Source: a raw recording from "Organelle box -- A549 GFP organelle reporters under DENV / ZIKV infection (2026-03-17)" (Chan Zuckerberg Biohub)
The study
Live A549 human lung adenocarcinoma cells, each well carrying one GFP-tagged marker (NPM1, H2BC21, ACTB, SLC3A2 or G3BP1), were imaged in 3D on a spinning-disk confocal every 6 h under four conditions: two uninfected wells, Dengue virus and Zika virus.

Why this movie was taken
It is one uninfected control field, well B5, from a collection made to follow organelle markers with and without virus; it was not chosen for what it shows. Left: GFP-tagged G3BP1, a marker for stress granules, as a maximum projection that may not span the cells' whole depth, reduced in size, gamma 0.7, fixed contrast; the brightest parts can saturate. Right: label-free phase, one plane, reconstructed from brightfield. 0.353 µm per pixel. Five frames, at 0, 6, 12, 18 and 24 h after the first frame; in infected wells filming began a few hours after virus was added. Cells can move, divide or detach unseen between frames. No correction for bleaching, drift or focus. Machine-predicted nucleus and membrane channels are not shown. Fields of one well may overlap and are not independent replicates.

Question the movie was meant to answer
Without virus, how is the G3BP1 signal distributed within cells, and do it, cell shape or cell number change over 24 h, as a baseline for the infected wells?

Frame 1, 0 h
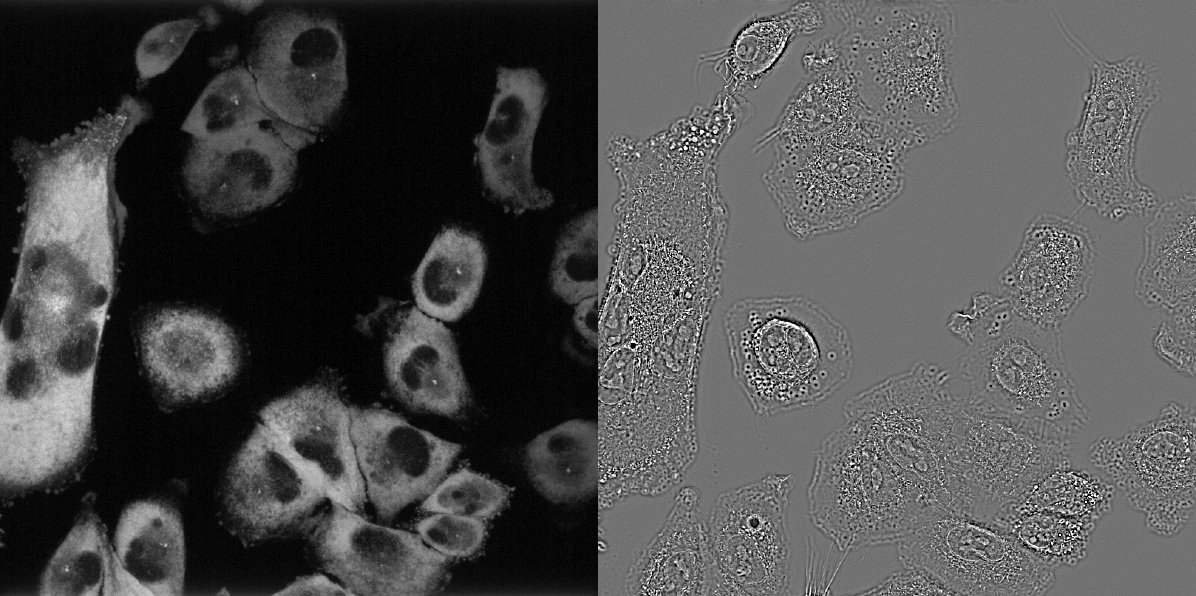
These A549 lung carcinoma cells carry GFP-tagged G3BP1, an RNA-binding protein that normally stays dispersed in the cytosol. In other work, when stress stalls translation and mRNA comes off polysomes, G3BP1 binds the exposed RNA and drives it to condense into stress granules; dengue and Zika viruses have both been reported to interfere with this. The experiment asks what G3BP1, cell shape and cell number do over a day without virus.

The cells now look largely unstressed: G3BP1 fills the cytoplasm and is mostly excluded from nuclei, and no cell holds the many large granules of an acute stress response. Many cells do have one or two tiny bright foci, often near the nucleus; these could be small G3BP1 assemblies or protein gathered at another structure, which this marker alone cannot settle.

The culture is subconfluent and varied. Most cells are spread and flat, and two small abutting cells are probably recent daughters. A giant cell holds about five nuclei around a G3BP1-rich centre, probably from failed cytokinesis or fusion; its strong signal may reflect thickness as well as expression. One isolated cell has a raised, refractile body above a thin skirt, and G3BP1 overlies its nuclear region, perhaps because cytoplasm above or below is projected onto it.

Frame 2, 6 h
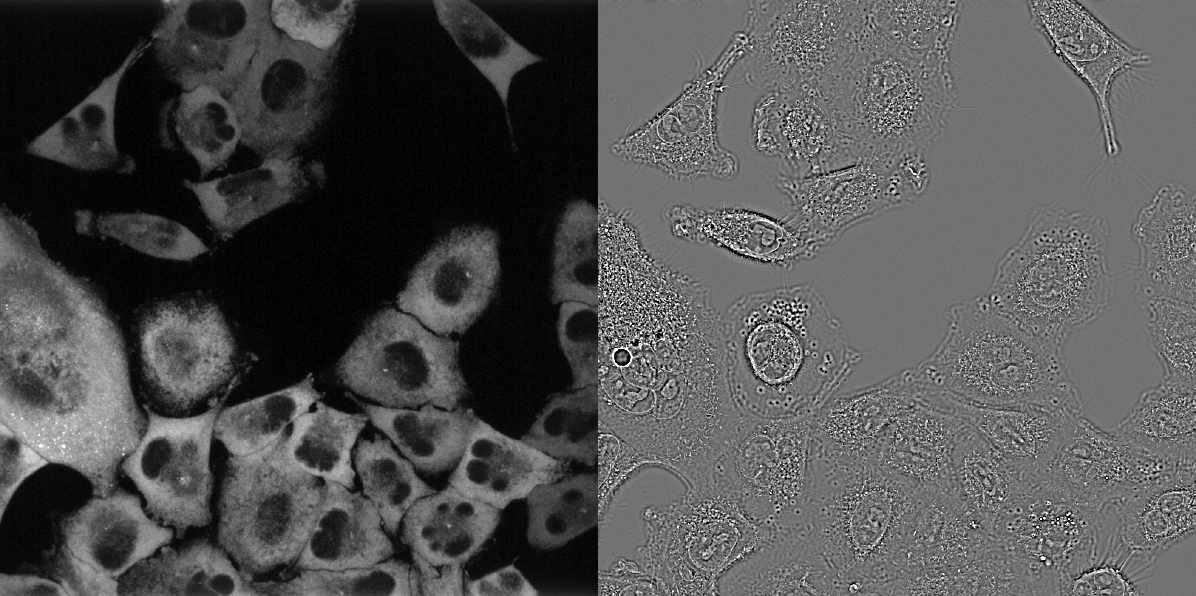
The giant cell now carries a cluster of small, bright G3BP1 puncta in the peripheral cytoplasm below its nuclei, where the signal was smooth at 0 h. The cell has also become broader and rounder. These may be small stress granules, perhaps favoured by its high G3BP1 level; raised G3BP1 alone can nucleate granules in other work. They could also be aggregates or protein held in vesicles. Either way, G3BP1 puncta can appear here without virus.

The other cells keep dispersed cytoplasmic G3BP1, often with only a focus or two beside the nucleus, so there is no culture-wide stress response.

The lower cells have packed into a more continuous sheet, and the field holds roughly 30 cells rather than 20. Division and immigration probably both contribute, but no mitosis is caught. Several of these cells have lobed or multiple nuclei, possibly from imperfect divisions. Elsewhere, tapered cells with long tails suggest active migration, while the raised cell has barely moved.

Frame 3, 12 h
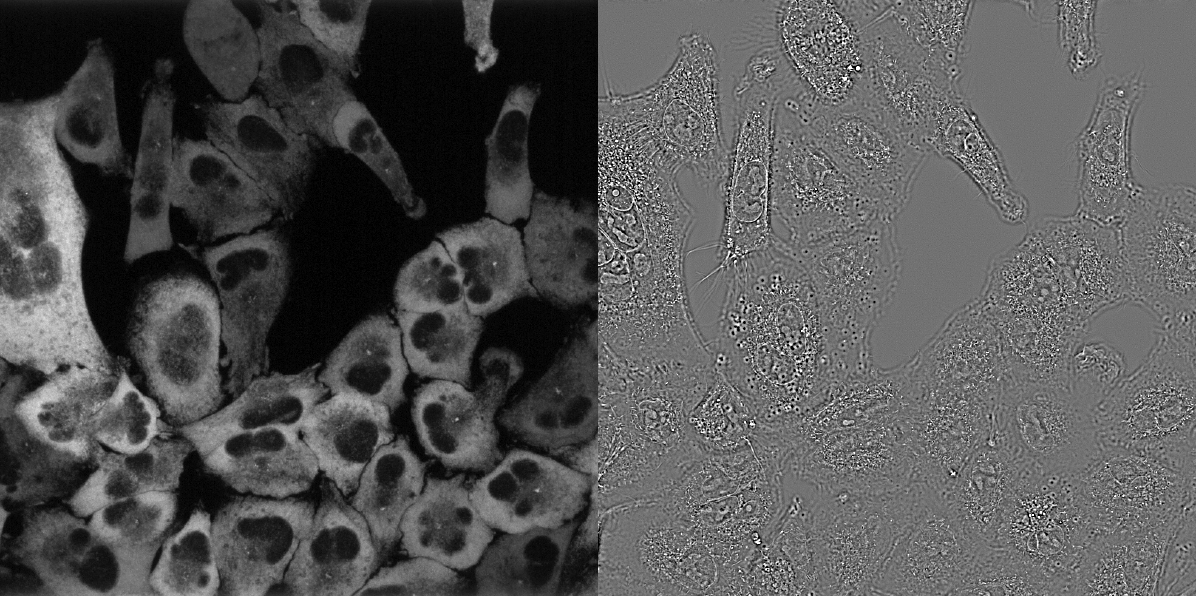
A large cell at the upper edge of the field is dividing: an irregular chromosome-like band crosses it, excluding G3BP1, and the rest of the cell holds even G3BP1 with no nuclear void. This is probably metaphase with the nuclear envelope gone, though the cell is only partly rounded. It shows directly that the uninfected culture is proliferating. The field now holds roughly 35–40 cells. Two abutting cells with facing nuclei at the edge of the lower sheet are probably recent daughters; cells moving in also likely contribute as the groups join across the gap.

The giant cell has lost its G3BP1 puncta: the cytoplasm below its nuclei is smooth again, broken only by tiny dark spots, probably organelles or vesicles that exclude the protein. Dissolving assemblies, as stress granules can do, would fit better than lasting aggregates. However, part of this cell has left the field, and the puncta could have moved with it or out of the imaged depth. Its G3BP1 signal remains high, so high expression alone does not keep puncta present.

The raised cell has flattened and elongated, losing its refractile ring. Its nuclear region now stands out as two touching dim areas with two oval outlines, so it is probably binucleate; this supports the earlier idea that overlying cytoplasm masked the nuclei. Elsewhere G3BP1 stays diffuse, with occasional small foci.

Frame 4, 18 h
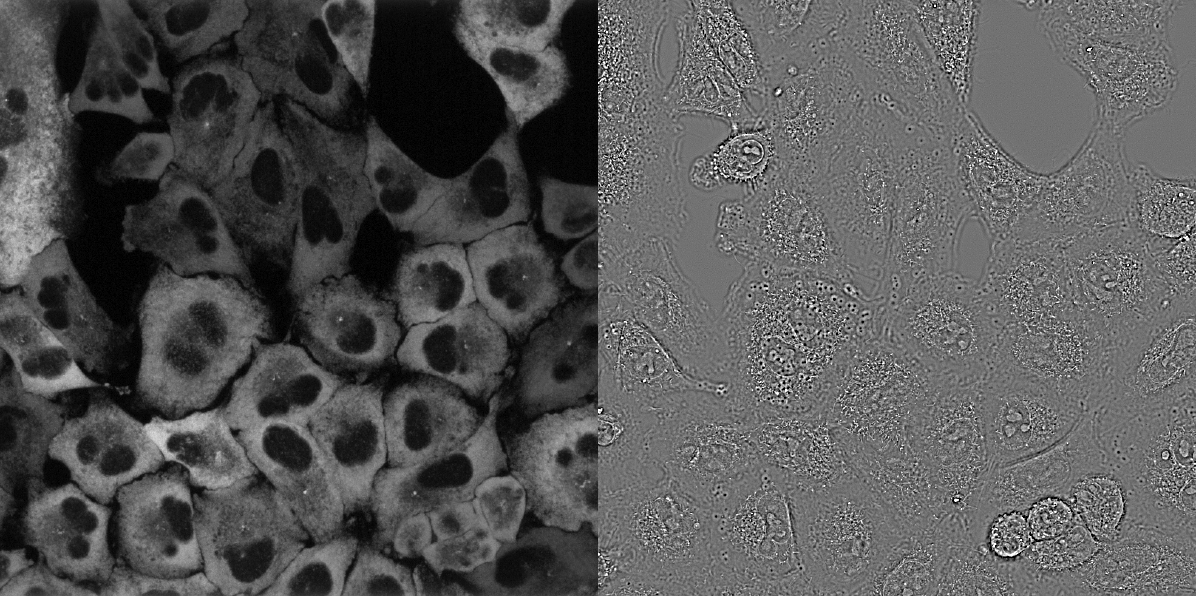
The culture is closing its gaps: the tapered cells bordering the large central space have been replaced by broad, abutting cells, leaving only smaller openings. Cells now cover about four fifths of the field, up from about 70% at 12 h, and roughly 45 are in view, so growth or immigration continues under these conditions.

The formerly raised cell has spread into a polygon, and its two nuclei now lie further apart, which strengthens the case that it is binucleate. Round inclusions still crowd its cytoplasm, perhaps lipid droplets or vacuoles, yet its G3BP1 stays diffuse.

Within the lower sheet, four small bodies lie together where a cell with a ring of several small nuclei or nuclear lobes sat at 6 and 12 h. Some are refractile and rounded, all hold G3BP1, and at least two show nucleus-like voids, one of them with several lobes. They are probably daughters of that cell from a multipolar division, since it alone seems to have gone from this spot; a dying cell breaking up remains possible, because the event itself fell between frames.

The giant cell is mostly out of view, and its visible cytoplasm looks grainier but shows no clear cluster of puncta. Elsewhere small foci persist, again without widespread granule formation.

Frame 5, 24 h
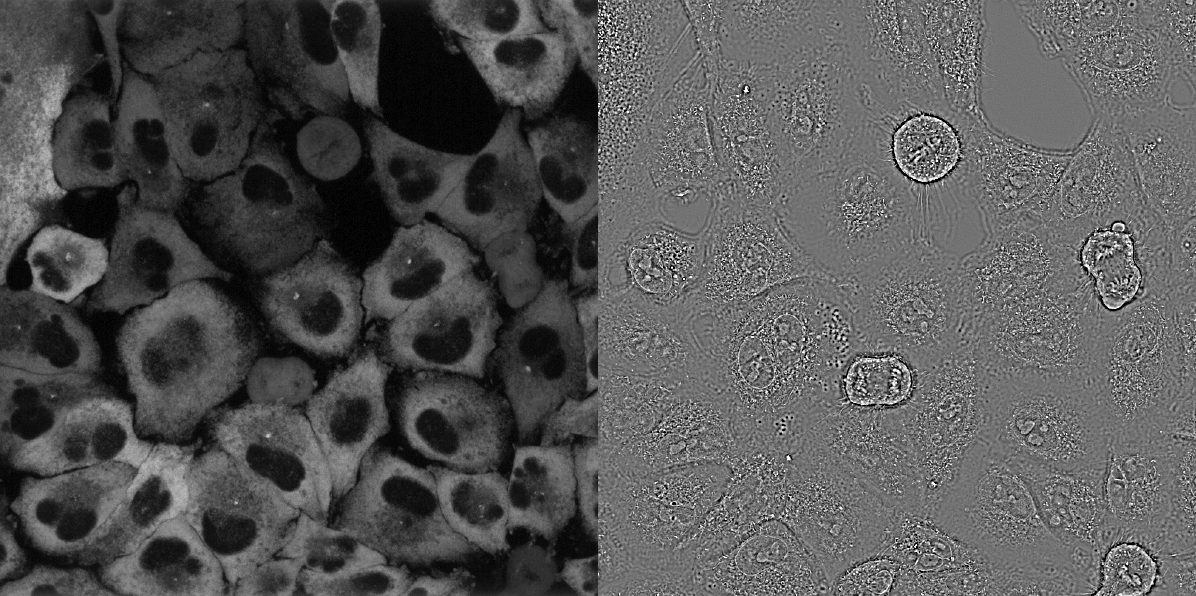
The uninfected culture is dividing actively, and this frame catches several stages at once. In the rounded cell beside the remaining central gap, a dense chromosome-like band and retraction fibres indicate mitosis, probably metaphase. The cell beside the binucleate one holds two parallel chromosome bands, as in anaphase, while a third, also with two bands, is pinched in two with a surface bleb, consistent with cytokinesis. A fourth rounded cell at the lower edge holds a compact dense band and no nuclear outline, so it is probably mitotic too. G3BP1 spreads through these cells without a sharp nuclear void, as expected once the nuclear envelope breaks down, and forms no obvious granules. Their dim signal could reflect incomplete depth coverage.

Small, flat cells now occupy the area of the 18 h cluster and have several nuclei or nuclear lobes, favouring an abnormal division over death, though their identity is uncertain. The formerly raised cell shows two distinct nuclear outlines, confirming that it is binucleate; in the imaged plane its inclusions have cleared from around the nuclei and lie mostly in a patch near its thin margin.

Over 24 h, cell number roughly doubled and cells packed together, while G3BP1 stayed mainly diffuse with occasional foci and one transient cluster: a baseline that is neither static nor entirely punctum-free.

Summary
G3BP1 is a cytosolic RNA-binding protein; in other work it condenses with untranslated mRNA into stress granules when translation stalls. In these uninfected A549 cells it stayed mostly dispersed and largely excluded from interphase nuclei from 0 to 24 h, with one or two tiny foci in many cells. The exception was a giant multinucleate, G3BP1-rich cell: its cytoplasm was smooth at 0 h, held a cluster of small puncta at 6 h, and looked smooth again at 12 h.

Meanwhile the culture went from scattered cells to a nearly continuous sheet, from roughly 20 cells to about 45 by 18 h and slightly more at 24 h, counting those cut by the edge; cell cover rose from just under half the field to about 85%. Tapered cells at 6 and 12 h suggest migration into the gaps, which broad, abutting cells had mostly filled by 18 h. A raised cell flattened between 6 and 12 h and proved binucleate. Division was caught at 12 h, in one large cell with a probable metaphase plate, and at 24 h, when at least three cells and probably four showed mitotic or cytokinetic forms. G3BP1 spread through all of them without a clear nuclear void.

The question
The movie answers this partly. All five frames show mainly diffuse cytoplasmic G3BP1 with sparse foci and no culture-wide granule response. The 6 h frame, set against 0 and 12 h, shows that a local cluster can occur without virus and is no longer seen six hours later, although part of that cell left view. Cell shape clearly changes, from isolated or tapered to packed, and number roughly doubles; 12 and 24 h prove division, but immigration cannot be separated from it. Six-hour gaps would miss brief granules. Display gamma, saturation and partial depth prevent judging expression by eye, and one field cannot represent the well.

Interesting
1. Many cells hold one or two G3BP1 foci beside the nucleus in every frame. Their number and position suggest, as a guess, the centrosome region; small granules or lysosomal accumulation are alternatives, since G3BP1 has a reported lysosomal role when stress granules are absent (PMC8586448). The foci are clear, their identity is not. Co-staining for pericentrin, a second stress-granule protein and LAMP1 would separate these, as would testing whether cycloheximide dissolves them.

2. Lobed or multiple nuclei are present at 0 h and common from 6 h. At 18 h four small bodies lay where a cell with several nuclei or lobes had sat at 6 and 12 h, and by 24 h flat cells, again with several nuclei or lobes, occupied the area. Multipolar or failed division could link these, with moderate confidence for the nuclei and low to moderate for the link. Imaging labelled chromatin every few minutes, here and in the parental line, would test it and any effect of tagging.

3. The puncta appeared in the giant, G3BP1-rich cell, where high G3BP1 or stress from abnormal ploidy might lower the threshold for condensation. However, its diffuse signal was similar at 0, 6 and 12 h, and in another uninfected well an ordinary-sized cell with no unusually bright diffuse signal also filled with puncta. So neither giant size nor high G3BP1 seems required, and confidence in this cause is low. Tagged-protein titration, poly(A) RNA staining and fast imaging of many giant and ordinary cells would test this.

